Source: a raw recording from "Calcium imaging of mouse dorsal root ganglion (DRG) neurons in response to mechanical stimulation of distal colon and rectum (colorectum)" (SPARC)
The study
The authors record ganglion neurons while the attached colorectum is stimulated mechanically (distension, mucosal shear) and chemically, to characterise colorectal afferents and locate them in thoracolumbar and lumbosacral DRG.

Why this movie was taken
It is one of many recordings, across ganglia and mice, and was not chosen for what it shows. It films a live ex vivo T12 DRG, still connected to the colorectum, from a 20-week male of the zymosan group. VGLUT2 sensory neurons express GCaMP6f (brighter when calcium rises); widefield. Only a small share of a ganglion's neurons serve the colon. The stimulus, read from the file name, is fluid flow along the colorectal lining; its onset is not recorded. Top: fluorescence as deposited, reduced in size. Bottom: the same field, aligned, showing each spot's rise over baseline relative to its surroundings (black none, white 4%), lightly smoothed; it hides whole-field changes, and movement, focus shifts or debris can light it up. Rings or crescents during shifts are probably dust on the optics. 175 frames, 0 to 34.8 s, one in 12 of 2100 kept, so brief events can be missed. Scale not recorded; the record's pixel size and frame rate don't fit this file.

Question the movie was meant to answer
Do any neurons in this ganglion change their calcium signal during colorectal mucosal shear, and if so, which and when?

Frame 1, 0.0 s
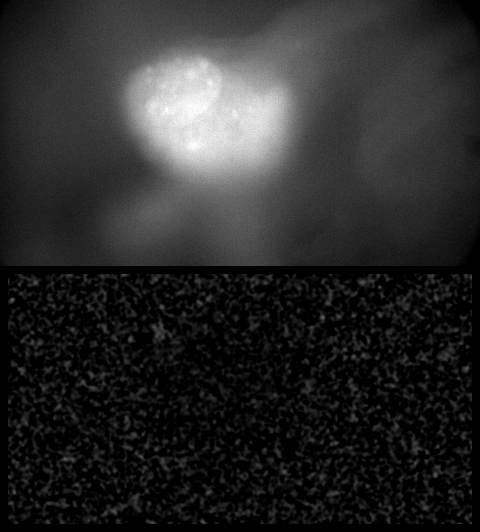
This thoracolumbar ganglion houses the cell bodies of pseudounipolar sensory neurons, each with one axon branch running to the periphery and another to the spinal cord. Colonic afferents reaching T12 travel mainly in the lumbar splanchnic nerve. From other work, flow across the mucosa can open mechanically gated channels in their endings, or act indirectly through epithelial transmitters such as serotonin. The resulting spikes invade the soma, open voltage-gated calcium channels and brighten GCaMP6f. The test is whether any of these neurons respond to shear; zymosan, given to provoke colorectal hypersensitivity, might lower their threshold, though one recording cannot show that.

The ganglion now appears largely quiet. Its dense GCaMP6f-expressing somata glow well above the dim trunks leaving it, probably spinal nerve and roots. Single cell bodies resolve best in one rounded lobe, while the rest blurs into out-of-focus glow, so responders deeper down could be missed. Bright somata here are not necessarily active, since expression level and focus also set resting brightness. In the relative-change view, no neuron stands clearly above noise; one faint, diffuse patch over the upper part of that lobe could be slight calcium elevation in a few cells or residual movement.

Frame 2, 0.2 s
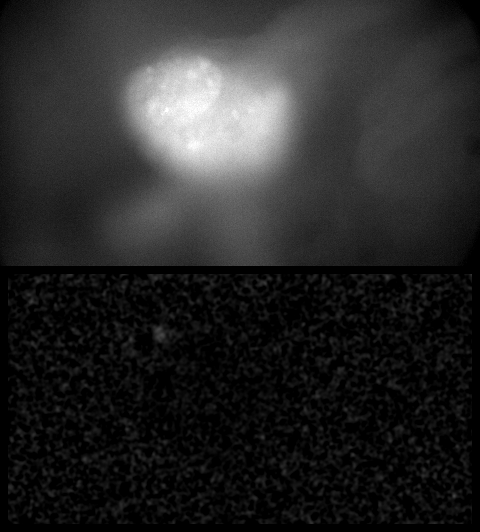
No neuron yet shows a calcium rise that can be separated from blurred glow. The faint patch in the upper part of the rounded lobe persists at roughly 1% over baseline and looks rounder, but the relative-change view is smoothed over time, so its return in the next frame is not independent evidence of a real signal. A soma below the surface with slightly raised calcium could look like this, and so could a slow drift in the glow of the tissue.

It stands out more mainly because the surrounding noise has fallen; the patch itself has not clearly brightened. GCaMP6f and somatic calcium clearance usually take several tenths of a second or longer to decay, so firing before the recording began, or ongoing low-rate activity, remains possible. With no onset seen, it cannot be attributed to shear. No other neuron shows a sustained rise.

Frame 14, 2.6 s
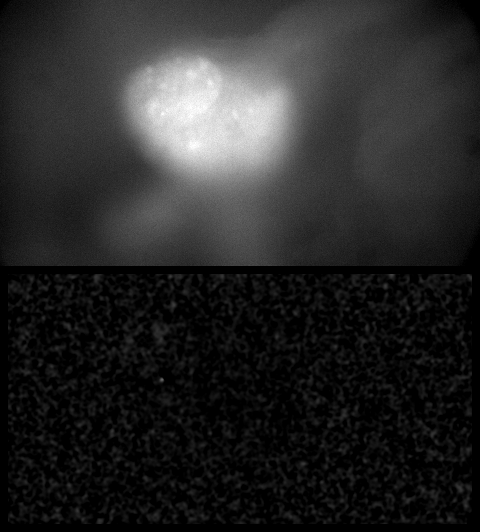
Two neighbouring neurons in the lower part of the rounded lobe probably change their calcium in opposite directions. A small cell body raises its GCaMP6f signal: barely detectable at 0.6 s and clear by 1.0 s, it climbs from about 5% to 10% brighter than the tissue around it and stays near that through 2.6 s. Repeated firing could sustain this, with each spike admitting calcium before the previous load is cleared. The ganglion hardly moves meanwhile and the other somata keep their contrast, so a shift is a poor explanation.

The larger body just beside it dims over the same time, from about 6.5% to 4% brighter than its surroundings. That fits a neuron that fired before the recording began and is now clearing calcium through pumps, exchangers and mitochondria. Such different courses in adjacent cells argue for independent activity, so far without any visible link to flow. The upper patch weakens and becomes more diffuse, which favours blurred glow over a particular active neuron.

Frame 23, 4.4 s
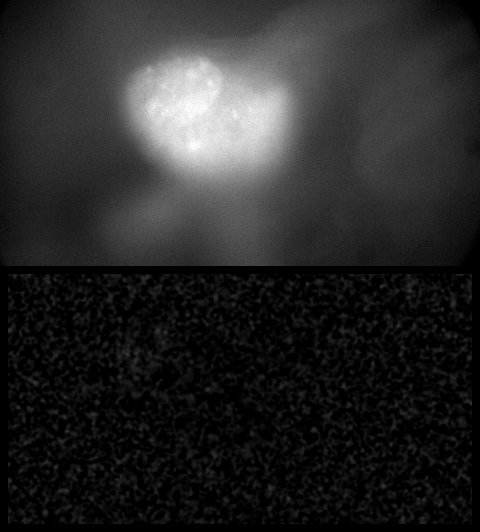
Both neighbouring neurons in the lower part of the rounded lobe now have falling or low calcium. The small one fades unevenly: its GCaMP6f signal slips from about 10% to 7% brighter than its surroundings and sinks into noise in the relative-change view by 4.4 s, as expected when a soma slows its firing and pumps, exchangers and mitochondria remove the load. It is smaller than most resolved somata, about two thirds the width of its neighbour's responding area, but it is a distinct body in the fluorescence view and holds its place. A small-diameter neuron, or one only partly in focus, fits better than dust or a shifted edge.

The larger neighbour reaches its lowest level, about 3% above the surrounding tissue, near 3.2-3.6 s, so its earlier load took roughly three seconds to clear.

The upper patch breaks up and spreads at about 1% over more of the lobe. Active neurons should stay as fixed, cell-sized spots, so this probably reflects blurred glow. No shear response is established.

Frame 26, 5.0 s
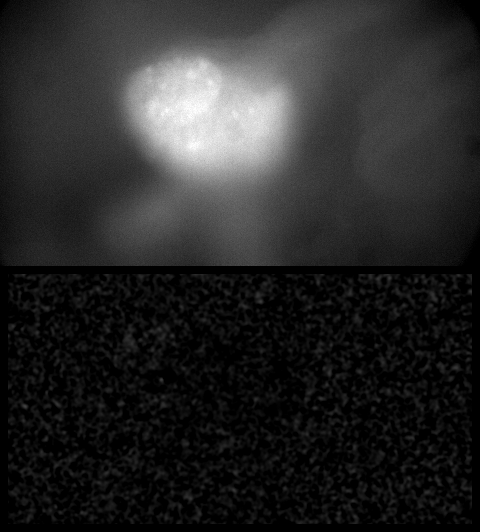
The larger neuron in the lower part of the rounded lobe may be starting to fire. After resting near its lowest level, its GCaMP6f signal steps up in the last frame, at 5.0 s, from about 3.5% to 5.5% brighter than its surroundings, too low to register over baseline in the relative-change view. One frame is thin evidence, but the ganglion has not moved, so spikes admitting calcium through voltage-gated channels are a plausible cause.

Its small neighbour keeps some calcium raised, hovering around 7-8% above the surrounding tissue, and reappears in the relative-change view at 4.8-5.0 s at about 1%. A sensory neuron firing at a low, irregular rate could do this, since each short burst would admit calcium that the soma then clears.

The upper patch keeps changing outline at about 1% without a stable, cell-sized core, which supports blurred glow over activity in particular neurons. Whether flow has begun cannot be read from these frames.

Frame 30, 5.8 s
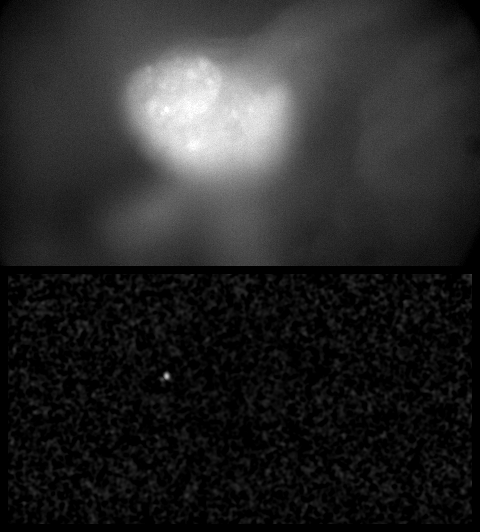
The larger neuron in the lower part of the rounded lobe is probably firing, giving the most convincing calcium rise so far. Its GCaMP6f signal climbs from about 5.5% to nearly 9% brighter than its surroundings between 5.0 and 5.8 s, and crosses into the relative-change view at 5.6 s, reaching roughly 3% there. A quick, still-climbing rise fits spikes invading the soma and opening voltage-gated calcium channels.

The whole ganglion also shifts slightly between 5.6 and 5.8 s. The neuron was already brightening for at least half a second, neighbouring somata keep their brightness, and so small a shift could add only about 1%, so movement did not make this rise. The shift could instead be the colorectum tugging on the nerve as flow takes hold. If so, the timing would suit a shear response, although the rise starting first leaves spontaneous firing possible.

The small neighbour stays visible at this cell's edge as a separate body, still moderately bright. The upper patch largely fades.

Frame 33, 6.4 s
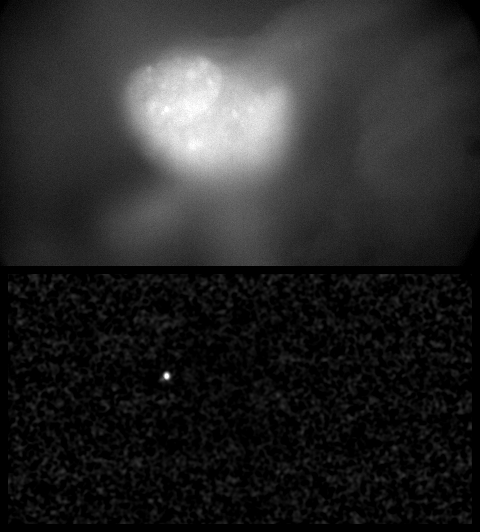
The same neuron in the lower part of the rounded lobe keeps loading calcium, which strengthens the case that it is truly firing. Its GCaMP6f signal climbs from roughly 3% over baseline at 5.8 s to the 4% display ceiling by 6.2-6.4 s. In the fluorescence view it flattens by then at about 9-9.5% above its surroundings, some 6% more than before the rise, although its brightest part is clipped there too. GCaMP6f usually peaks within about a tenth of a second of a single spike, so a climb from 5.0 to about 6.2 s fits continuing spikes whose calcium entry outpaces clearance.

The ganglion has settled in its new position, and other somata have not brightened to match, so the shift just before does not account for this. The small neighbour at its edge is still faintly bright. Sustained firing would suit an afferent driven by flow if the shift marks its start, but spontaneous discharge remains possible without a recorded stimulus time.

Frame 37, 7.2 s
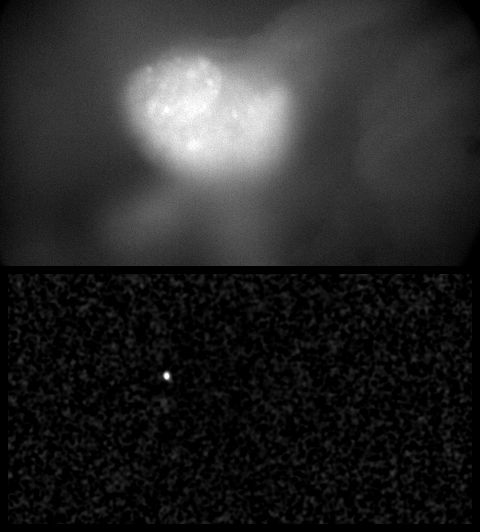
The first neuron, in the lower part of the rounded lobe, keeps its calcium high throughout this interval. Its GCaMP6f signal stays at or above the 4% display ceiling in every frame from 6.4 to 7.2 s, and in the fluorescence view it shows no decay. Earlier this cell cleared a smaller load within about three seconds, so continued spiking that keeps voltage-gated channels admitting calcium is the likelier cause of the flat top, although less than a second is too short to settle it.

The small neuron against its side dims and is lost in the relative-change view by 7.2 s, while the first stays bright. Light scattered from the first cell would not fade alone, so the small cell is probably clearing its own calcium.

A diffuse patch of about 1% lies well below the first neuron by 7.2 s; it is too faint to call a further responder. Sustained activity in one cell suits the sparse colonic supply of this ganglion, but does not identify it as a colonic afferent or shear as its trigger.

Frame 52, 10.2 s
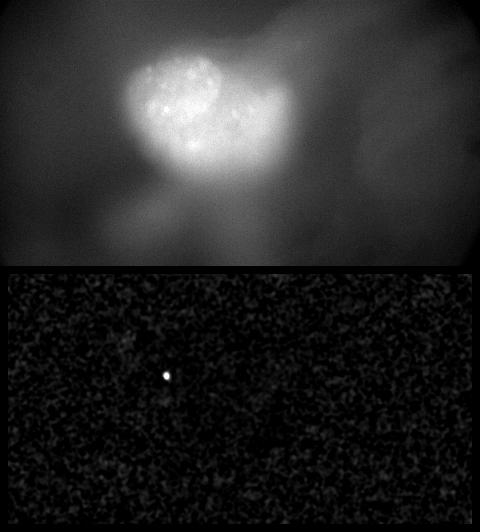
The first neuron, in the lower part of the rounded lobe, holds its calcium high for another three seconds. Its GCaMP6f signal stays at or above the 4% ceiling throughout, and in the fluorescence view, where only its brightest part is clipped, the cell holds or creeps up slightly, about five seconds after the rise began. A few spikes would leave a signal that falls well within that time, so continued or repeated firing, with calcium entry keeping pace with pumps and mitochondrial uptake, is increasingly likely. Such persistence would suit a slowly adapting afferent under continuing flow, but also ongoing spontaneous discharge.

The small neuron beside it continues to clear calcium, down to about 4% above its surroundings by 8.6 s.

The diffuse patch farther below recurs in place, clearest at 8.2-8.8 s and fainter by 10.2 s, at about 1%. The ganglion neither moves nor changes sharpness here, so a deeper, blurred neuron is now more plausible than a shift, though the signal is too weak to count.

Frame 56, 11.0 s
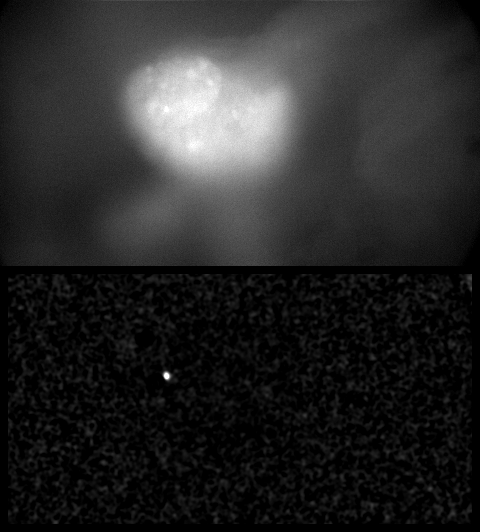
The active neuron in the lower part of the rounded lobe shows no visible fall in calcium. Its GCaMP6f signal stays at or above the 4% ceiling in every frame to 11.0 s, on the same cell body, so the elevation has now lasted nearly five seconds. That adds a little support for continued spiking over slow clearance of one early load, but the ceiling still hides any slow decline.

No second neuron joins it. The diffuse patch just below sinks almost into the noise by 11.0 s, while the bright cell holds steady. A weak patch in the upper lobe, visible at 10.2-10.8 s, also fades without forming a cell-sized core, which again suits out-of-focus glow or slight movement. Activity stays restricted to a single cell, and without a flow onset it cannot be assigned to shear.

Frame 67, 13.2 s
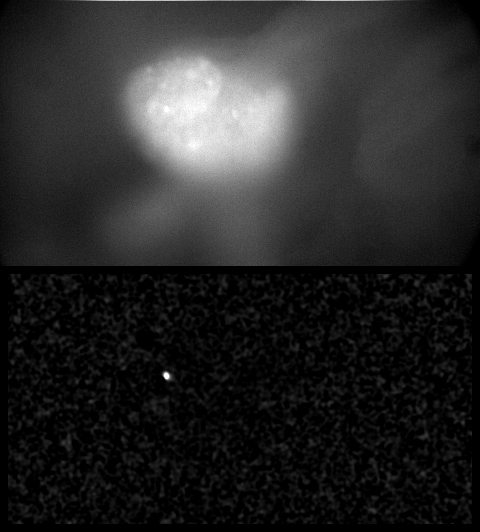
The active neuron in the lower part of the rounded lobe still holds its calcium high, now about eight seconds after its rise began. Its GCaMP6f signal stays at or above the 4% ceiling in every frame to 13.2 s, and in the fluorescence view the cell shows no decline. Pumps and mitochondria would have cleared much of a single early load by now, so continued or repeated spiking remains the likelier cause, although its rate cannot be read.

No other neuron joins it. Its small neighbour drops to about 2-3% above the surrounding tissue, its lowest so far, so two adjacent cells are clearly independent: one fully loaded, one near rest. The diffuse patch farther below returns faintly by 13.2 s, still without a cell-sized core. The lobe's somata keep their sharpness and position, so neither focus nor movement explains one strong, stable signal among quiet neighbours. The neuron's link to shear remains untested.

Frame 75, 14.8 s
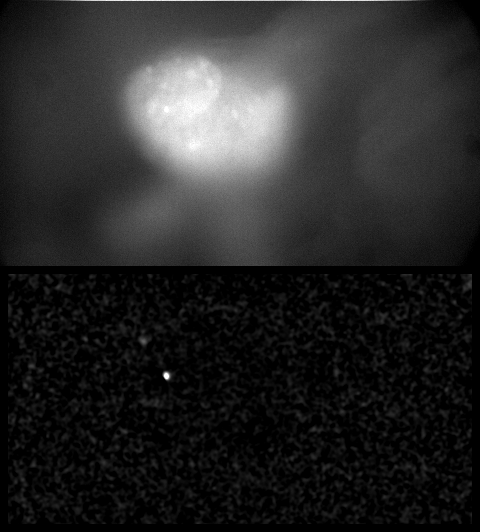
The first neuron, in the lower part of the rounded lobe, keeps its calcium high, its GCaMP6f signal at or above the 4% ceiling in every frame, nearly ten seconds after the rise began. Continued or repeated spiking remains the likeliest cause.

A second cell near the outer edge of the upper lobe is probably starting to respond. In the fluorescence view its signal lifts off a flat level at about 14.2-14.4 s and is roughly 2-3% brighter by 14.8 s, when a patch of about 1.5% first becomes clear in the relative-change view. Spikes admitting calcium would do this. The dark area at that site until about 14.0 s does not mean that the cell had dimmed, because its fluorescence was steady beforehand; it lies just below the baseline chosen for the display. The neighbouring somata keep their sharpness and position, so a return to focus is unlikely. The rise is still young, and neither cell can yet be tied to shear.

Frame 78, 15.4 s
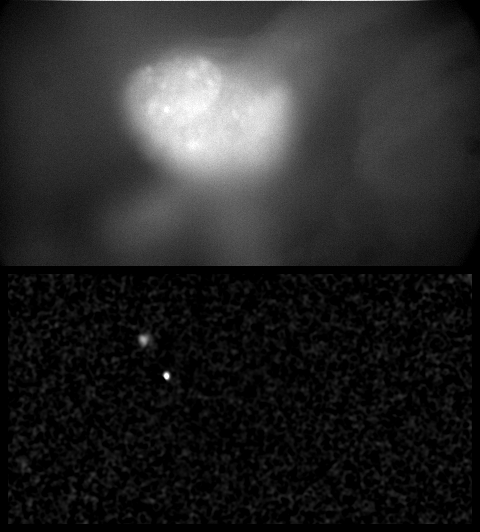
A second neuron, near the outer edge of the upper lobe, is now probably firing. Its GCaMP6f signal climbs in every frame, from about 1.5% over baseline at 14.8 s to between 2 and 3% by 15.4 s, in one place and with no plateau yet; against the surrounding tissue it has gained about 5% since 14.2 s. A climb lasting about a second fits successive spikes adding calcium faster than the soma clears it, rather than a single spike. The signal is broader and softer than the first neuron's, so this is probably a larger soma or one below the focal plane. Neighbouring somata show no matching rise and no change in sharpness or position, so a focus change is not a good explanation.

The first neuron stays at or above the 4% ceiling. Its rise began about nine seconds earlier, so the two might differ in threshold or receptive field under flow, or be firing independently of it.

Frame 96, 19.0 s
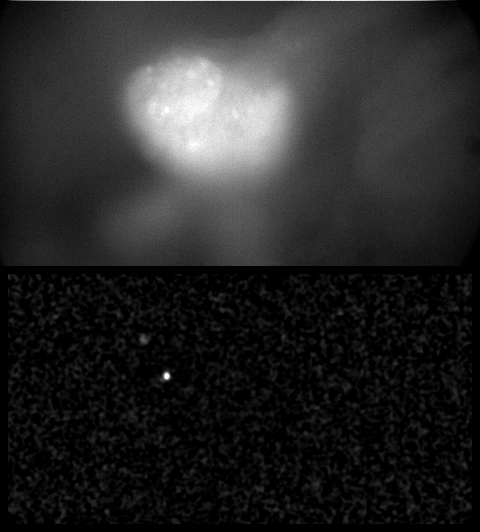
The second neuron, near the outer edge of the upper lobe, has probably slowed its firing sharply and is now clearing its calcium. Its GCaMP6f signal peaks at about 3% over baseline near 16.0-16.2 s, sags only slightly to about 18 s, then falls to little more than 1% by 19.0 s. A rise within about two seconds followed by a slower fall at one fixed site fits a burst of spikes, then removal of calcium by pumps, exchangers and mitochondria. A few late spikes could have prolonged the plateau.

The first neuron stays at or above the 4% ceiling, now for about 13 seconds, so its calcium dynamics clearly differ. Under steady flow this could mean slowly versus rapidly adapting afferents, but unrelated spontaneous firing would look similar without stimulus timing.

The small neuron beside the first is probably firing again: from about 3% above its surroundings near 17 s it reaches 6-7% by 19.0 s, still climbing, while the ganglion lies still. A faint glow begins just beyond it.

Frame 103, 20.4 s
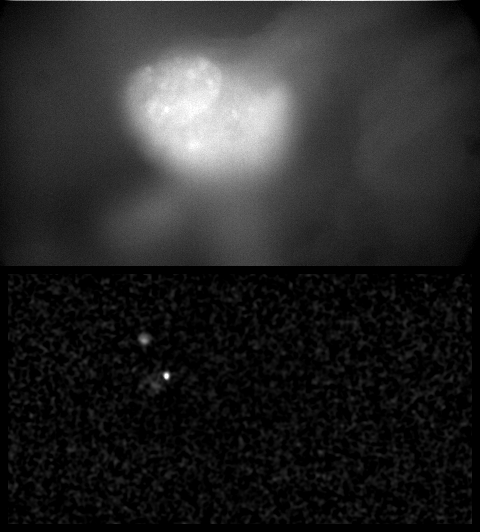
The small neuron beside the first fires a clear burst. Its GCaMP6f signal peaks at about 10% above its surroundings near 19.6 s, up from about 3% near 17 s, then falls to about 6% by 20.4 s, a rise and decay at one fixed, compact site. The ganglion does not move and the first neuron holds steady at the 4% ceiling, now for over 14 seconds, so this is probably a third active neuron rather than a shifted edge. A broader glow next to it also builds to about 2% and stays; its cell-like size and fixed centre would suit a deeper, blurred neuron, though scattered light is possible.

The second neuron, near the outer edge of the upper lobe, probably fires again. Its signal stays near 1% over baseline until about 19.6 s, then climbs from 20.0 s to roughly 2-2.5% by 20.4 s at the same site. A renewed rise after partial clearance fits a second group of spikes. Intermittent firing in both cells could follow unsteady flow or be spontaneous.

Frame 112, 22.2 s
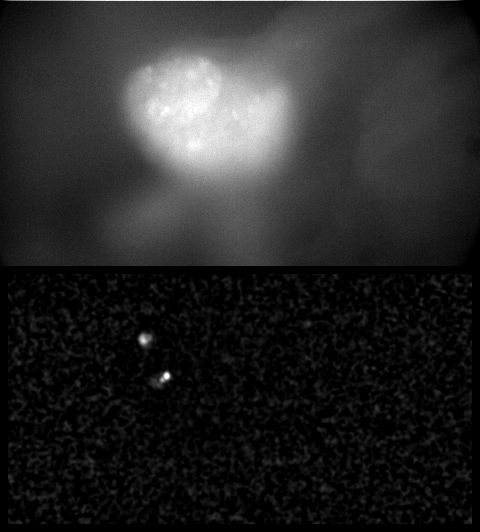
The small third neuron, against the first, fires another burst. Its GCaMP6f signal climbs again from 20.8 s to about 11% above its surroundings by 22.0-22.2 s, where it stands out beside the first neuron in the relative-change view. A second rise and fall at the same compact site, with the ganglion still, makes a shifted edge unlikely. The broader glow beyond it persists in place at about 2%, so a fourth, deeper neuron remains possible.

The second neuron, near the outer edge of the upper lobe, probably fires a further group of spikes. Its signal holds near 2% over baseline to 21.6 s, then climbs to 3% or more by 22.0-22.2 s, its strongest so far. Fresh calcium entry on top of an uncleared load fits this stepwise rise and supports intermittent firing.

The first neuron stays at or above the 4% ceiling, now for about 16 seconds. Near-coincident rises in the second and third neurons could reflect shared flow input or chance.

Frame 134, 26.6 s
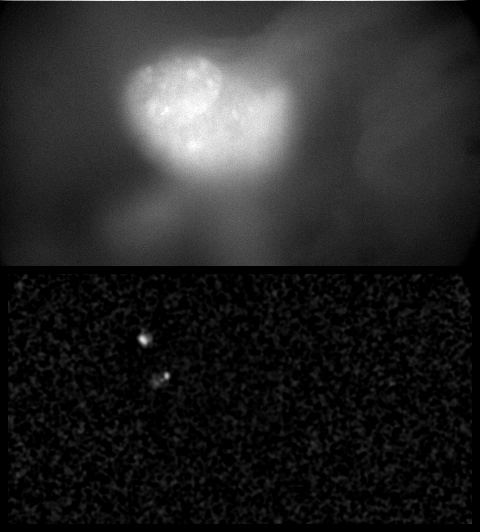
The first neuron, in the lower part of the rounded lobe, is probably beginning to slow its firing. Its GCaMP6f signal stays near or above the 4% ceiling until about 25.2 s, then falls to roughly 2.5-3% by 26.6 s. In the fluorescence view the decline is gentler, from about 9.7% to 8.7% above its surroundings, and starts near 23-24 s; the glow beside it raises the surroundings it is measured against and exaggerates the drop. Calcium entry now falls a little short of clearance, as in an adapting afferent, while the ganglion has not moved.

The second neuron, near the outer edge of the upper lobe, rises to about 3.5% by 22.8 s and stays there, so further spiking probably offsets clearance. This divergence argues against a focus change across the lobe.

The small third neuron keeps firing in bursts, with calcium peaks near 24 and 25.8 s and partial clearance between. The broader glow beyond it dips near 23-24 s and recovers. If flow is driving all three, they adapt differently; independent firing remains possible.

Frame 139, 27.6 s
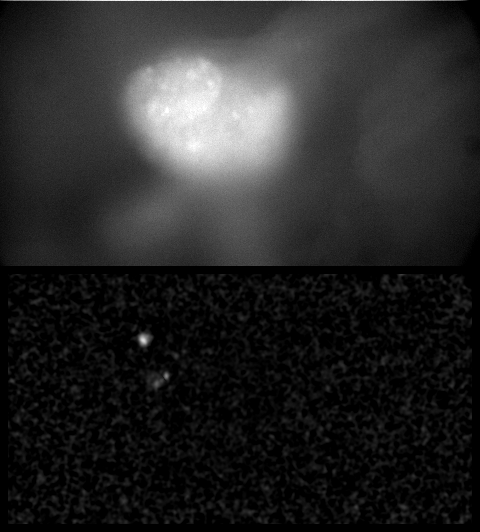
The first neuron, in the lower part of the rounded lobe, goes on losing calcium slowly. Its GCaMP6f signal slips from roughly 2.5-3% over baseline at 26.6 s to about 2% by 27.6 s, but the cell is still about 8% brighter than its surroundings, far above the 3% of its quietest moment. Firing that is waning, with calcium entry slightly below clearance, fits better than firing that has stopped.

The ganglion shifts between 27.4 and 27.6 s, opposite to the shift at 5.6-5.8 s. Together they bracket about 22 s in one position and could mark flow starting and stopping, though this is a guess. The somata keep their sharpness, so focus has not visibly changed.

The second neuron, near the outer edge of the upper lobe, holds at about 3% or more, so continued spiking probably still balances clearance there. The small third neuron stays moderately loaded, and the glow beyond it persists in place at about 1-1.5%, possibly a deeper, blurred neuron. A faint spot in the middle of the lobe appears with the shift, so it is not trusted.

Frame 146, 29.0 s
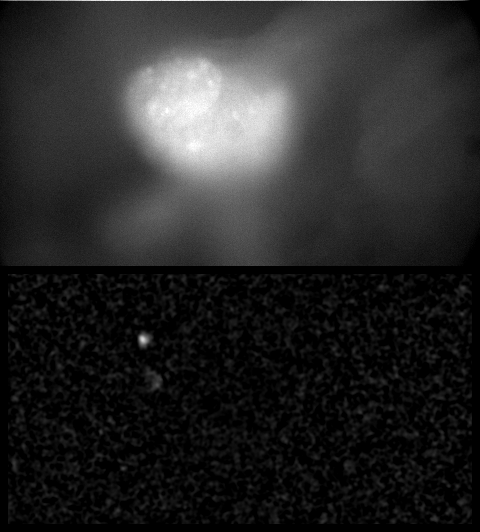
The first neuron, in the lower part of the rounded lobe, still holds raised calcium although it drops out of the relative-change view. Its GCaMP6f signal there has almost gone by 28.4 s and cannot be told from noise by 29.0 s. In the fluorescence view it is still about 7% brighter than its surroundings, more than twice its quietest level before the main rise. It crosses the baseline chosen for the display, which lies above the cell's resting level, rather than returning to rest. The decline stays gradual: pumps, exchangers and mitochondria outpace calcium entry, probably because firing is tailing off.

The second neuron, near the outer edge of the upper lobe, stays at about 3% or more, so continued spiking probably still offsets clearance. The small third neuron eases slightly, and the glow beyond it keeps its place at about 1%, looking like a crescent only because it borders these cells. If the shift at 27.5 s marks the end of flow, the second neuron outlasts it, but without recorded flow timing adaptation cannot be separated from independent firing.

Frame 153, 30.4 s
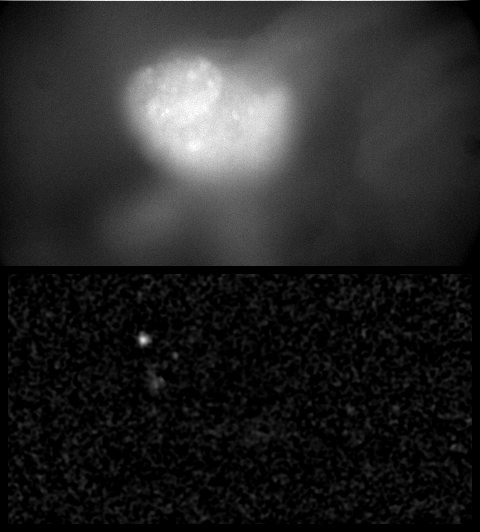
The second neuron, near the outer edge of the upper lobe, probably keeps firing. Its GCaMP6f signal holds at about 3-4% over baseline from 29.0 to 30.4 s at the same site. Calcium stays high there while the first neuron continues to sink, from about 7% to 6.5% above its surroundings, so the two remain out of step. So slow a fall, compared with the few seconds this cell needed to clear at the start, suggests firing that fades rather than stops.

A further cell, in the middle of the rounded lobe between these two, may be starting to respond. A compact signal emerges at 30.0 s and reaches slightly more than 1% by 30.4 s, at the spot that faintly appeared with the shift at 27.5 s. A few spikes admitting calcium could do this. The spot is small and the ganglion is still creeping sideways, so it remains a candidate.

The small third neuron is steady between bursts, and the glow beyond it persists at about 1% around an unmoved centre, which suits a blurred, deeper cell. Nothing here ties firing to shear.

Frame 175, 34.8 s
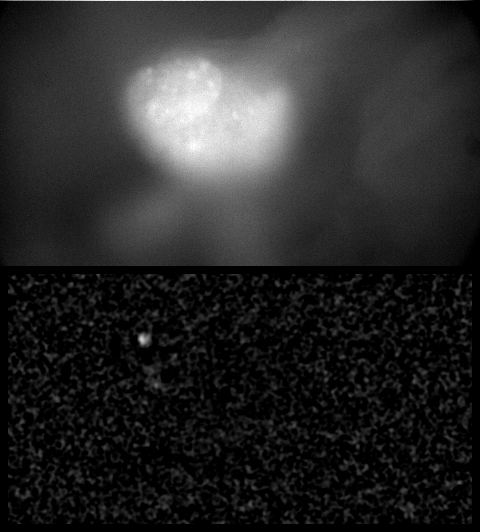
The second neuron, near the outer edge of the upper lobe, probably fires until the recording ends, about 20 s after its first rise. Its GCaMP6f signal holds at about 3-4% over baseline to 34.0 s and is still above 3% at 34.8 s. The first neuron keeps sinking in the fluorescence view, from about 6.5% to 4.3% above its surroundings, and only now nears its quiet level.

The middle-lobe candidate brightens to about 2% by 31.2 s, fades by 32 s and recovers weakly near 34 s. A few spikes followed by clearance could do this, but the signal is small and the tissue is drifting. The small third neuron fires one more brief burst, peaking near 33.2 s and cleared by about 34 s. The glow beyond it persists.

Overall, three neurons probably changed their calcium: the first from 5.0 s with a slow decline after about 24 s, the second from about 14.3 s, the third in repeated bursts from the start. Their sparseness would suit colonic afferents under flow, but without a recorded onset, repeats or a no-flow control, spontaneous firing remains possible.

